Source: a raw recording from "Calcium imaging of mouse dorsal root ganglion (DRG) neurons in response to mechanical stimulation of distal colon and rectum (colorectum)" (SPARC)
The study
The authors image whole DRGs, ex vivo and still connected to the colorectum, to characterise how colorectal sensory neurons respond to distension, mucosal shear and chemical stimuli, and where those neurons lie in thoracolumbar and lumbosacral ganglia.

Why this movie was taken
It is one of many recordings, not chosen for its content. It shows the S1 DRG of a female mouse (15.5 weeks, saline group). VGLUT2 sensory neurons express GCaMP6f (brighter when calcium rises); widefield. The stimulus, read from the file name, is fluid flow along the colorectal lining; its onset is not recorded. Only a small share of the neurons serve the colon. Top: fluorescence, reduced in size. Bottom: same field, aligned, each spot's rise over baseline relative to its surroundings (black none, white 4%), lightly smoothed in space and time. It hides field-wide changes; focus shifts, movement or debris can light it up, and rings or crescents during shifts are probably dust. 175 frames, one in 12 of 2100, cover about 35 s (timed from this mouse's other recordings); brief events can be missed. Scale unknown.

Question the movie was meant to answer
Does fluorescence change in any neurons of this ganglion during the recording, and if so where, when and for how long?

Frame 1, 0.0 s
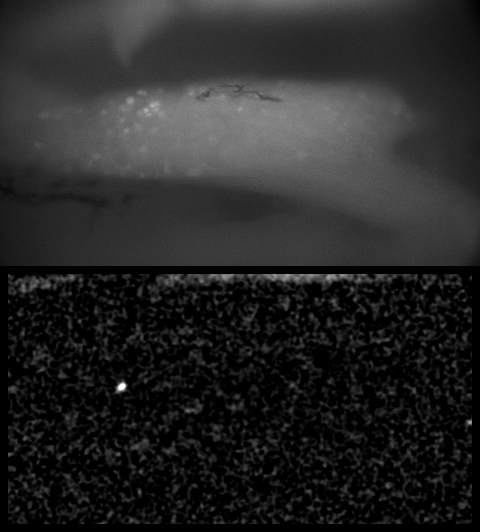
This is a sensory ganglion, the S1 DRG, still wired to the colorectum. Its neuronal cell bodies sit among satellite glia and axon bundles, and each sends one branch to the periphery and one toward the spinal cord. Stretch or shear in the gut wall opens mechanosensitive channels at the nerve endings. If the resulting spikes invade the soma, voltage-gated calcium channels open and GCaMP6f brightens, then fades over a second or so as calcium is cleared. Fluid flow along the lining should recruit only the few neurons that supply the colon and respond to shear.

Most of the ganglion is at rest: round somata, densest in a cluster toward one end, glow steadily, and the rise map shows only noise over them. Resting glow reports indicator level and focus as well as calcium, so the brightest cells need not be active. One soma-sized spot within that cluster is already well above its baseline. It lies over a dim cell between brighter neighbours, not over one of the bright somata, so one neuron probably holds raised calcium as the recording opens. Whether it is firing spontaneously, was driven by flow or is recovering from earlier activity cannot be told, as stimulus onset is unknown. The diffuse rise along the field margin lies outside the ganglion and is not neuronal.

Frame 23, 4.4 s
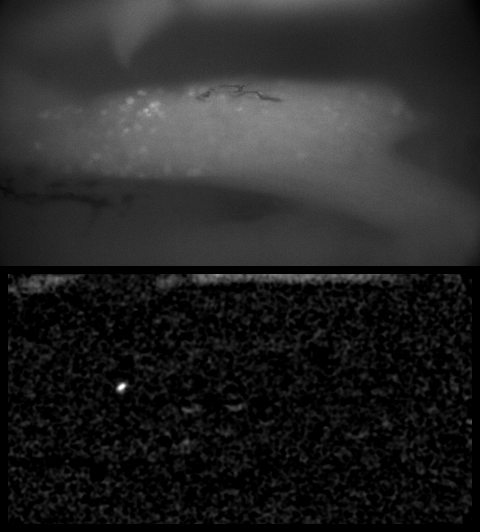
The same neuron still holds raised calcium 4.4 s into the recording, but at a lower level than at the start. Its fluorescence begins about 9% above rest, drops to about 6% over roughly half a second near 2.8 s, then holds; the map saturates at 4%, so most of this step is hidden.

A single brief burst should have cleared from a GCaMP6f-filled soma within a second or two, and recovery from one large load should keep falling. A step down to a plateau therefore favours a neuron still firing, but more slowly, with each spike topping up calcium through voltage-gated channels. Slow clearance by mitochondria and pumps is not excluded. The ganglion does not visibly move at the step, so movement is an unlikely cause.

A second neuron, between the cluster and the ganglion's lower edge, fires a brief burst: its signal rises to about 3.5% by 0.8 s and is gone by about 2 s. No other neuron shows a sustained rise, so there is no sign of recruitment by flow. The faint crescents mid-ganglion are probably from a shift, not cells.

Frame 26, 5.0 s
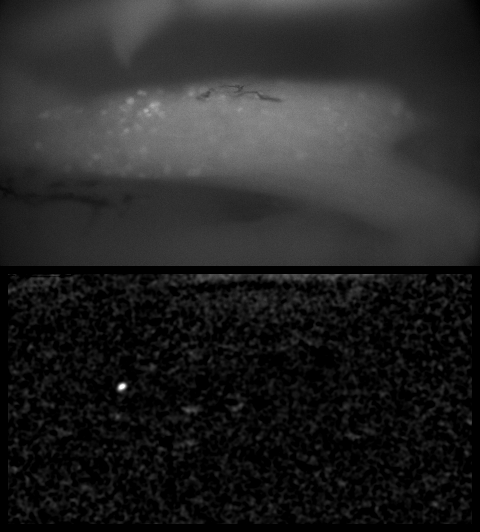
The active neuron keeps its calcium raised through 5.0 s, and the level it reached near 3.0 s has not fallen further. Its signal stays confined to the same soma, at about 6% above rest for some two seconds. Simple recovery from one large load should only fall, so this plateau leans toward continued firing, with spikes replacing calcium about as fast as pumps and mitochondria remove it. The evidence is modest, since one cell's plateau could also come from slow release of calcium by mitochondria. The rise outside the ganglion dims abruptly at 5.0 s, pointing to a small movement or focus change, but the plateau was already established.

A faint spot appears just beside this neuron at 5.0 s, but it is barely above noise and seen only once, so it does not yet count as a second responder. The mid-ganglion crescents persist without becoming soma-shaped, and the other neurons remain quiet, so there is still no visible recruitment by flow.

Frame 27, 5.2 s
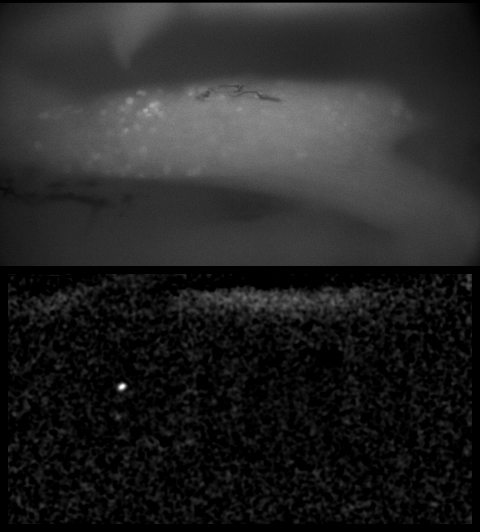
The ganglion itself moves, while the same single neuron still holds raised calcium and no other has joined it. In this 0.2 s step the tissue is displaced by a fraction of a soma's width. The mid-ganglion crescents vanish and the diffuse band outside the ganglion changes abruptly with it. A pull through the nerve from a gut being filled could do this: in a distension recording of this same ganglion, similar displacements come in four steps of about 5 s, the pressure steps used in this preparation (PMC6513768). Flow may therefore be starting to load the colorectal wall, but its timing is unrecorded, so this is an inference.

The first neuron's signal survives the displacement on the same soma, only slightly lower, which makes calcium likelier than an effect of position. The loss of the crescents supports reading them as dust or movement rather than neurons. Continued firing and slow clearance of an earlier calcium load both remain possible. The faint spot beside this neuron has not grown above the noise, and recruitment is not yet visible.

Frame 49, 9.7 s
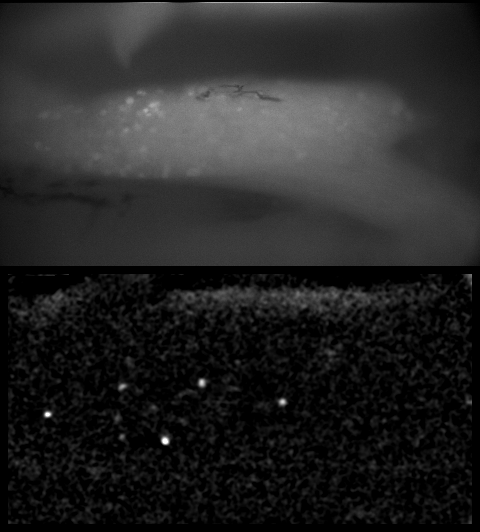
Four more neurons raise their calcium almost together, the first sign of recruitment. They lie near one end, at the lower edge, mid-ganglion and farther along. All begin within 5.6–6.0 s, about half a second after the ganglion was displaced, reach half their rise by 6.0–6.4 s, then hold through 9.7 s. None coincides with a bright resting soma; the end and lower-edge signals lie just beside one. Dim or deeper neurons would look like this.

Near-synchronous onset in scattered cells suggests a shared input, plausibly flow loading the gut wall, with sustained firing maintaining calcium. Flow timing is unknown, so this is a guess. The displacement was a single abrupt step, whereas these signals lag it and climb over a second or more, so movement alone is an unlikely cause.

Other neurons only burst. One near the margin in the far part of the ganglion peaks at 7.8 s and fades within a second. Another, between the end and lower-edge neurons, rises from about 7.2 s and fades by about 9 s.

The first neuron falls near baseline by 6.8 s, then partly recovers by 9.7 s. Because it dropped as the ganglion moved, movement could contribute.

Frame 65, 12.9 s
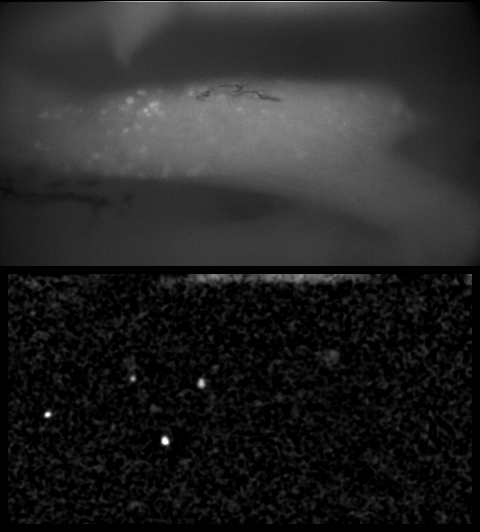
The recruited neurons now part ways: one stops while three keep their calcium raised. The neuron farthest along the ganglion dims slightly by 10.3 s, is at about half by 10.7 s and is back in the noise by about 11.5 s. This smooth fall, over about a second, fits firing that stopped, followed by pumps clearing calcium and GCaMP6f releasing it. Its response lasted roughly 5 s.

The end, lower-edge and mid-ganglion neurons hold through 12.9 s, so they are probably still firing. If flow is continuing, the difference could mean that the far neuron adapts faster or that shear at its ending has eased.

The first neuron's partial recovery peaks near 10.7 s, at about half its opening level, and reaches the noise by about 12.3 s. The ganglion was displaced further over much of that time, so movement may contribute. A compact spot then appears in the cluster from 12.7 s, beside the first neuron and over a different cell. Its abrupt rise to about 3.5% is probably a brief burst, though the ganglion is shifting back as it appears.

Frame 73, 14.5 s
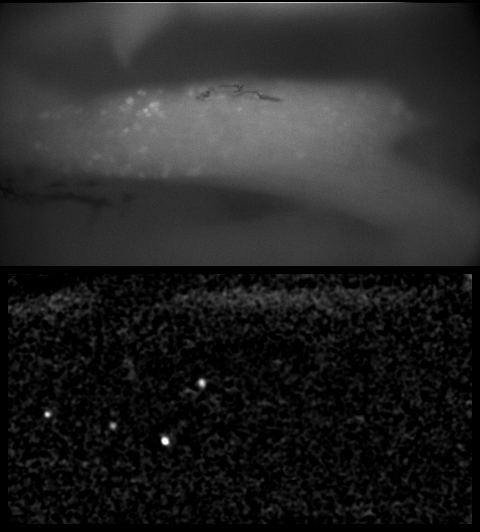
A neuron between the end and lower-edge neurons fires again while the three sustained responders keep their calcium raised. It is the soma that burst near 0.8 s, before the ganglion moved. Its signal peaks at 13.5 s, weakens slightly, then peaks again at 14.5 s, at about 4% above rest, near a dim resting soma. Its onset precedes the larger change in the band outside the ganglion, and it stays in one place, so it is more likely a calcium rise than movement. Because the same cell was active before any recruitment, it is probably firing spontaneously or only loosely driven by flow, rather than being a late, higher-threshold responder.

The mid-ganglion and lower-edge neurons hold steady, consistent with continued firing. The end neuron is slightly dimmer by 14.5 s, but the background is shifting, so this is not yet a clear decline. The cluster spot seen at 12.9 s fades over about half a second from its peak, as a brief calcium transient would. The broad, faint patch farther along the ganglion disperses as the background shifts, so it was probably not a neuron.

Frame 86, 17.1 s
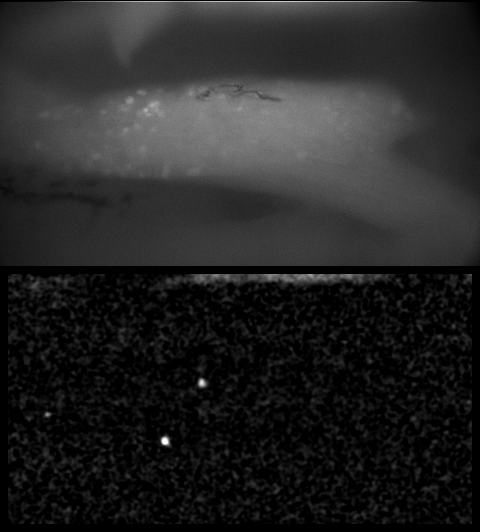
The population response keeps shrinking: two neurons lose calcium while the mid-ganglion and lower-edge neurons hold theirs. The bursting cell between the end and lower-edge neurons fades by 14.9 s and is near the noise by 15.3 s. Its two peaks together lasted only about 2 s, which fits two short bursts, each followed by clearance.

The end neuron falls from about 7% above rest to about 4% over roughly 14.3–15.5 s, rebounds a little near 16.3 s and then holds near that lower level. Its firing has probably slowed rather than stopped. Adaptation at its ending or easing shear could each do this. Movement may contribute, since crescents appear mid-ganglion around 15.3–15.7 s and then vanish.

The two persistent neurons stay on the same spots through these shifts, now about 10 s after onset, which favours continued firing by slowly adapting cells. In the far part of the ganglion, a soma distinct from the first far neuron shows a weak rise, about 2%, near 16.5 s. It is too small and brief to count alone.

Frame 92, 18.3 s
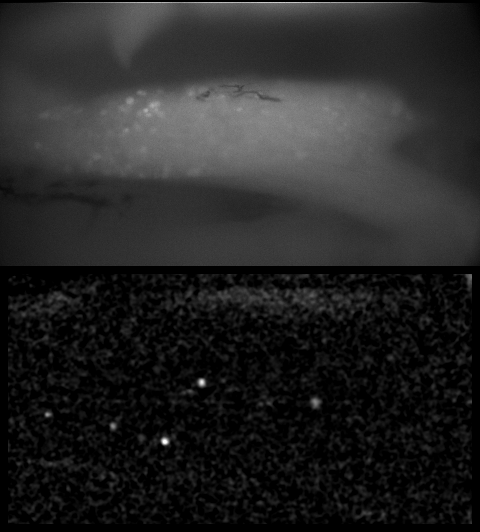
A second neuron in the far part of the ganglion raises its calcium, halting the decline in the number of active cells. Its signal strengthens from 17.1 s, holds for about half a second, then grows again by 18.3 s. Because it starts before the background shifts at about 17.9–18.1 s and stays in one place, calcium is likelier than movement. The spot is soft-edged and has no distinct resting soma, as out-of-focus cells would. It lies several soma widths beyond the far neuron that fell silent near 11 s, and the persistent neurons have not moved, so it is a different cell, and the first far neuron remains silent.

The neuron between the end and lower-edge neurons bursts again, rising from about 17.9 s to about 3% at 18.3 s. It grows during the shift, when faint streaks also appear beside the mid-ganglion neuron, but it sits exactly on the soma that burst before.

The mid-ganglion and lower-edge neurons keep their calcium raised. The end neuron holds, slightly stronger at 18.3 s, so it is probably still firing. Renewed or fluctuating shear could explain these changes, but flow timing is unknown.

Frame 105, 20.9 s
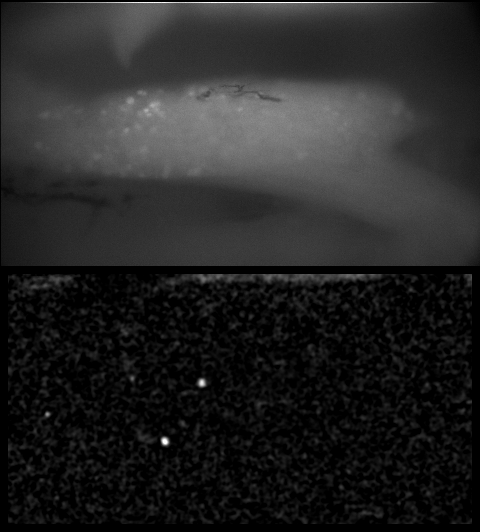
The response shrinks back to its persistent core as the intermittently active neurons let their calcium fall. The second far neuron weakens from 18.7 s, fires a second, equal burst peaking near 19.5 s and is in the noise by about 20.7 s. The cell between the end and lower-edge neurons does much the same: it fades by 19.1 s, returns at 19.7 s on the same soma and is near the noise by 20.5 s, though crescents are present too.

One neuron in the bright cluster fires a brief burst, on the same cell that flashed at 12.9 s. Its signal is barely above noise at 19.1 s, reaches nearly 8% by about 19.5 s and is down to about a third by 20.9 s. This fast rise and decay over about a second fit GCaMP6f after a few spikes, though it began during a shift.

The mid-ganglion neuron is unchanged, now about 14 s after onset. The lower-edge neuron loses about a quarter of its rise between 17.8 and 19.3 s and does not fully regain it, so its firing may have slowed. The end neuron persists weakly.

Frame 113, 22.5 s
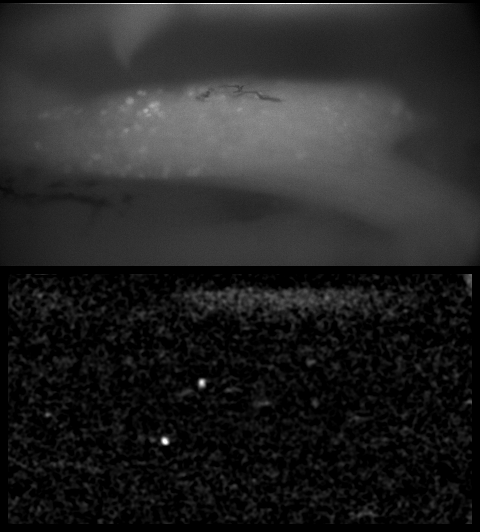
The two slowly adapting neurons keep their calcium raised while other cells add only brief activity. The mid-ganglion neuron is unchanged about 16 s after onset, and the lower-edge neuron stays at its new, slightly lower level. The ganglion drifts part-way back toward its starting position near 21.3 s, as it did near 13.3 and 17.3 s, a cycle of about 4 s that could reflect colon contractions or uneven flow. Neither neuron follows it closely, so sustained firing remains the likeliest explanation.

A soma near the margin in the far part of the ganglion lights up abruptly at 21.9 s, weakens by 22.3 s and is low by 22.5 s. It is the same soma that burst at 7.8 s and is neither of the two far neurons. A few spikes, followed by calcium clearance, could produce this, and its return on one spot makes movement unlikely.

The cell between the end and lower-edge neurons bursts again, from 21.5 to about 22.3 s. The cluster neuron is nearly back to baseline by 21.5 s. The end neuron stays modestly raised, at less than half its early level, consistent with sparse firing or slow clearance.

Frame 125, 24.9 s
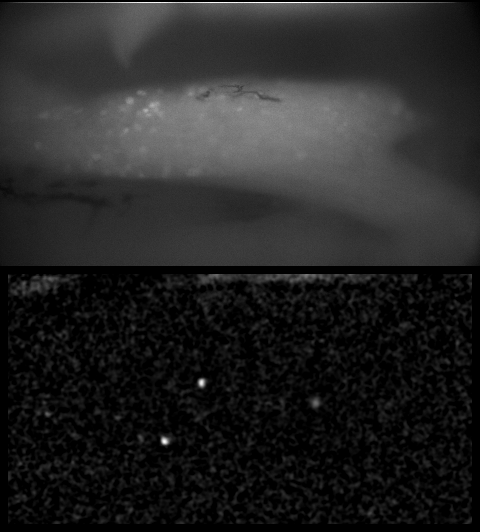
The second far neuron now fires in separate bursts, while the mid-ganglion and lower-edge neurons keep their calcium raised. Its signal jumps between 22.5 and 22.9 s, falls to about a third by 23.7 s, then rises again, less strongly, at 24.5 s. A fast rise with a decay over most of a second fits GCaMP6f after a few spikes, with the second burst probably smaller. The background barely changes at either onset, so calcium is much likelier than movement; only the last fade coincides with a field shift. These bursts sit on the soma active at 17–20 s, not on the one near the margin that flashed at 21.9 s, so two different far neurons are firing intermittently.

Intermittent shear, a rapidly adapting ending or spontaneous firing could each produce such bursts. The two sustained responders, now about 18 s after onset, survive the shift at 24.9 s that erases the mid-ganglion crescents, which again favours continued firing. The end neuron is fading, to roughly a third of its early level.

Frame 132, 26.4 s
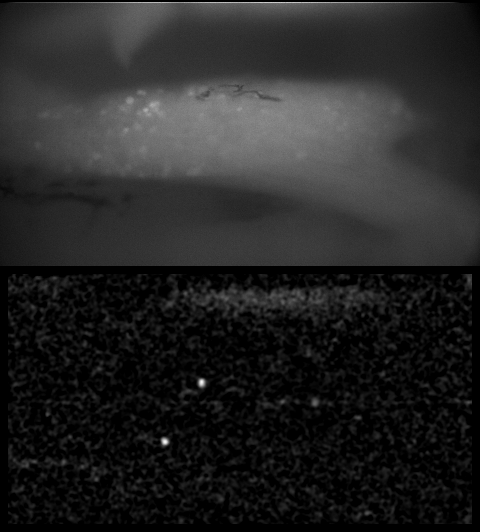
The second far neuron fires again, adding another burst to its intermittent train while the two slowly adapting neurons stay active. Its calcium falls from 24.9 s to a low trace by 25.1–25.3 s, jumps by 25.7 s, holds through 25.9 s and is weak again by 26.4 s. The repeated fast rise and slower fall on one spot fit short groups of spikes, each followed by calcium clearance. The onset coincides with a change in the band outside the ganglion, but the signal then fades while the mid-ganglion crescents strengthen, so movement alone is an unlikely cause. Since 18.5 s its bursts have come about 1–3.4 s apart: too irregular to call a rhythm, and not matched one for one to the ganglion's 4 s swings. That leaves fluctuating shear at its ending or spontaneous firing.

The mid-ganglion and lower-edge neurons hold raised calcium about 20 s after onset, so sustained firing remains likely. The end neuron sinks into the noise by 26.4 s, suggesting that its sparse firing has paused or ended.

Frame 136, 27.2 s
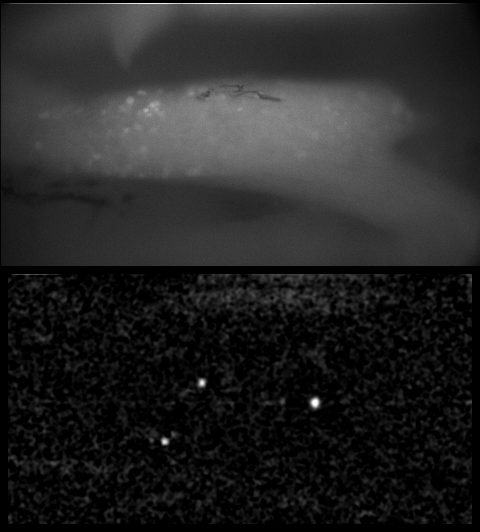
The second far neuron fires again, and this time its calcium builds up rather than jumping. Its signal climbs at each step from a faint trace at 26.4 s to the largest and among the brightest in the map at 27.2 s, about 6–7% above rest. Smoothing over time blurs the onset, but a climb of about 0.8 s is longer than its earlier abrupt rises. This fits a train of spikes, each adding calcium faster than pumps and buffers remove it. Most of the rise comes while the band outside the ganglion is steady, and that band dims only at 27.2 s, so movement is an unlikely cause. Stronger shear at its ending or a longer spontaneous burst could each drive it.

The mid-ganglion neuron remains at its usual level about 21 s after onset. The lower-edge neuron stays raised too, at the level it has held, within a little, since about 19 s, so neither shows a clear new slowing of firing. The faint speck beside the lower-edge neuron is not counted, and the end neuron stays nearly silent.

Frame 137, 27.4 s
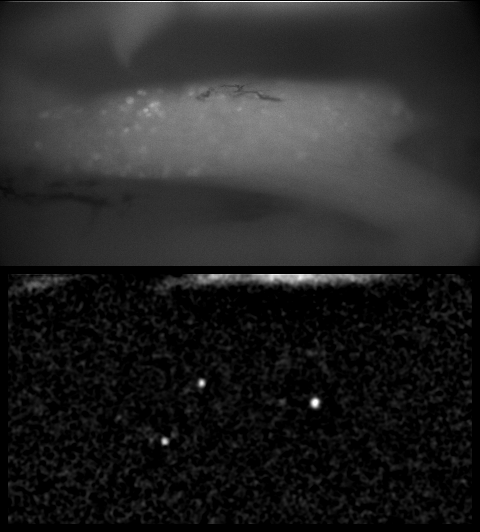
The ganglion starts to swing back toward its starting position, while the same three neurons keep their calcium raised and none joins or drops out over this 0.2 s. The second far neuron remains the largest spot, unchanged in size and place, and its fluorescence has levelled off at about 6.5% above rest. Either it is still firing or its spikes have only just stopped: GCaMP6f releases calcium too slowly for a pause this short to show.

The tissue moves during this step, and the band outside the ganglion brightens sharply, yet all three signals stay compact on their own spots. That supports calcium in cells over movement, most usefully for the far neuron's latest burst. The displacement that preceded recruitment is therefore easing before the sustained signals do. If it reflects load on the gut wall, that load may be coming off, but this step alone cannot show it.

The mid-ganglion and lower-edge neurons, still raised about 21 s after onset, show no fall. The speck beside the lower-edge neuron fades, and a faint spot between the mid-ganglion and second far neurons stays too near noise to count.

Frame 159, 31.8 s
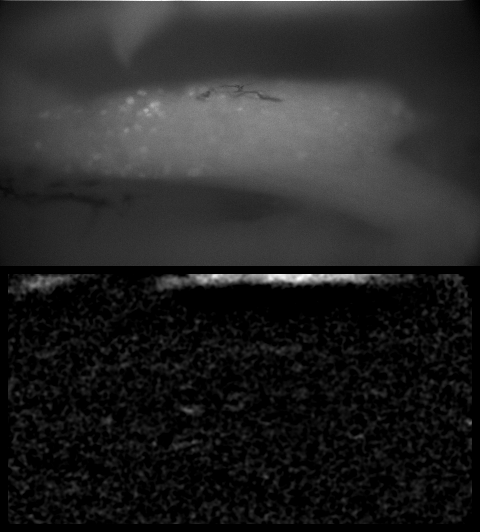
The population response ends: all three active neurons lose their raised calcium almost together, just after the ganglion returns to its starting position. The displacement that began at 5.2 s is gone by 27.6 s; the neurons start to fall then, are near half by 28.0 s and in or near the noise by about 29 s, with only a trace left in the second far neuron. A fall of about a second after an abrupt movement fits firing that stopped, followed by calcium clearance and GCaMP6f release, rather than movement itself.

Independent adaptation would probably have ended these cells at different times. Onset and offset that each follow a displacement suggest a common mechanical drive lasting about 22 s, plausibly the flow, though its timing is unrecorded. The mid-ganglion crescents return at 28.2 s because the tissue is back where it began.

The soma near the far margin, which flashed at 7.8 and 21.9 s, lights up again from 29.0 s, peaks near 29.4 s and is gone by 30.4 s. Firing after the shared drive has stopped, it is probably a spontaneous burster. Otherwise the ganglion stays quiet through 31.8 s, with only the crescents, not cells, above the noise.

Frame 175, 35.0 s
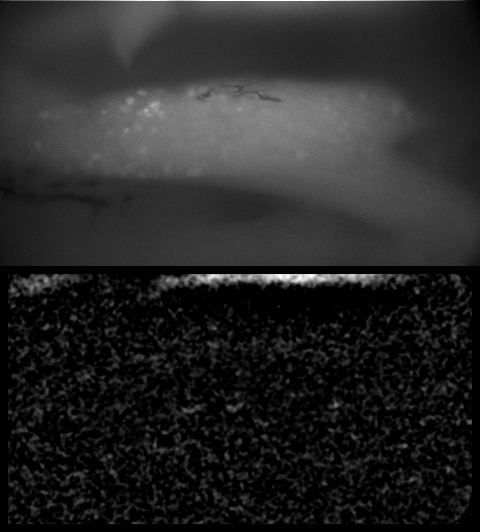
The shared response does not return before the recording ends, but one new neuron fires. The mid-ganglion and lower-edge neurons remain at baseline for about 6 s after their shared fall, with no rebound, and the end neuron and bright cluster add no clear response. This silence favours a drive that stopped, plausibly the flow, over a brief lapse in firing, although flow timing is unrecorded and adaptation cannot be excluded.

A small soma in the far part of the ganglion, just beyond the second far neuron and distinct from it, brightens twice on the same spot. It rises from about 32.4 s, peaks near 33.0 s, is near the noise at 34.0 s and peaks again at 34.6–34.8 s, each time about 3% above rest. The ganglion is not shifting at these times, so two short bursts of spikes are likely. Coming 5 s after the shared drive ended, they are probably spontaneous rather than driven by flow.

Overall, a few scattered neurons responded together between about 6 and 28 s: two with sustained calcium, others declining or stopping early, as slowly and more rapidly adapting afferents might. Several more burst briefly, some before or after that window.

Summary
Colorectal sensory neurons turn mechanical force at their endings into spikes. Spikes reaching the soma admit calcium, which GCaMP6f reports. One cluster neuron already held raised calcium at 0 s; it stepped down near 2.8 s, fell near baseline by 6.8 s and recovered partly before fading by about 12.3 s. At 5.2 s the ganglion was abruptly displaced, and four scattered neurons rose almost together from 5.6–6.0 s. The mid-ganglion and lower-edge neurons stayed raised until about 28 s. The end neuron declined, reaching the noise by 26.4 s, and the first far neuron stopped by about 11.5 s. A second far neuron was active from about 17 to 20.5 s and burst repeatedly from 22.5 s. The ganglion returned to its starting position by 27.6 s, and the remaining active cells fell within about a second. Other cells burst briefly, some outside this window.

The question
Yes: fluorescence changes in at least nine neurons, probably eleven. The movie answers where, when and for how long well, but only partly shows why, because flow onset is unrecorded. The first neuron is clear at 0.0 s. The 9.7 s frame shows the four-cell response: mid-ganglion and lower-edge (about 22 s each), end (about 20 s, declining) and first far cell (about 5 s). The 18.3 s and 26.4 s frames show the second far cell and the persistent pair. Brief bursts come from a far-margin cell (7.8, 22 and 29.4 s), a cell between the end and lower-edge neurons (0.8, 13.5–14.5, 18.3, 19.7 and 21.9 s) and a cluster cell (12.9 and 19.7 s). Less certain are a neighbour of that intermediate cell (7.2–9 s) and a last far cell (33.0 and 34.7 s).

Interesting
1. The shared response starts and ends just after the ganglion is displaced and released, so one mechanical drive of about 22 s is likely. In two distension recordings of this ganglion, the mid-ganglion, end and first far neurons also rise in steps. They may therefore sense stretch that flow adds to the wall, not only shear. Earlier work found no S1 afferents responding to both stimuli (PMC6513768), and in a second flow recording the mid-ganglion neuron stayed silent without such a displacement. Recording colon pressure during flow should separate stretch from shear.

2. The second far neuron joins about 11 s late and fires in irregular bursts that do not follow the ganglion's 4 s swings one for one. It could track local shear or fire spontaneously. The bursts are fairly secure, though the far cells lie along a faint line in the map that may be a camera effect. The far-margin and intermediate cells burst outside the shared window and in other recordings, which favours spontaneous firing for them. Imaging without flow would test this.

3. The first cluster neuron drops as the group rises. This could be coincidence, movement or inhibition within the ganglion, which other work suggests is possible through GABA (PMC5409786). I have low confidence in any link. Repeated trials, then GABA-A receptor block in the ganglion, would test it.

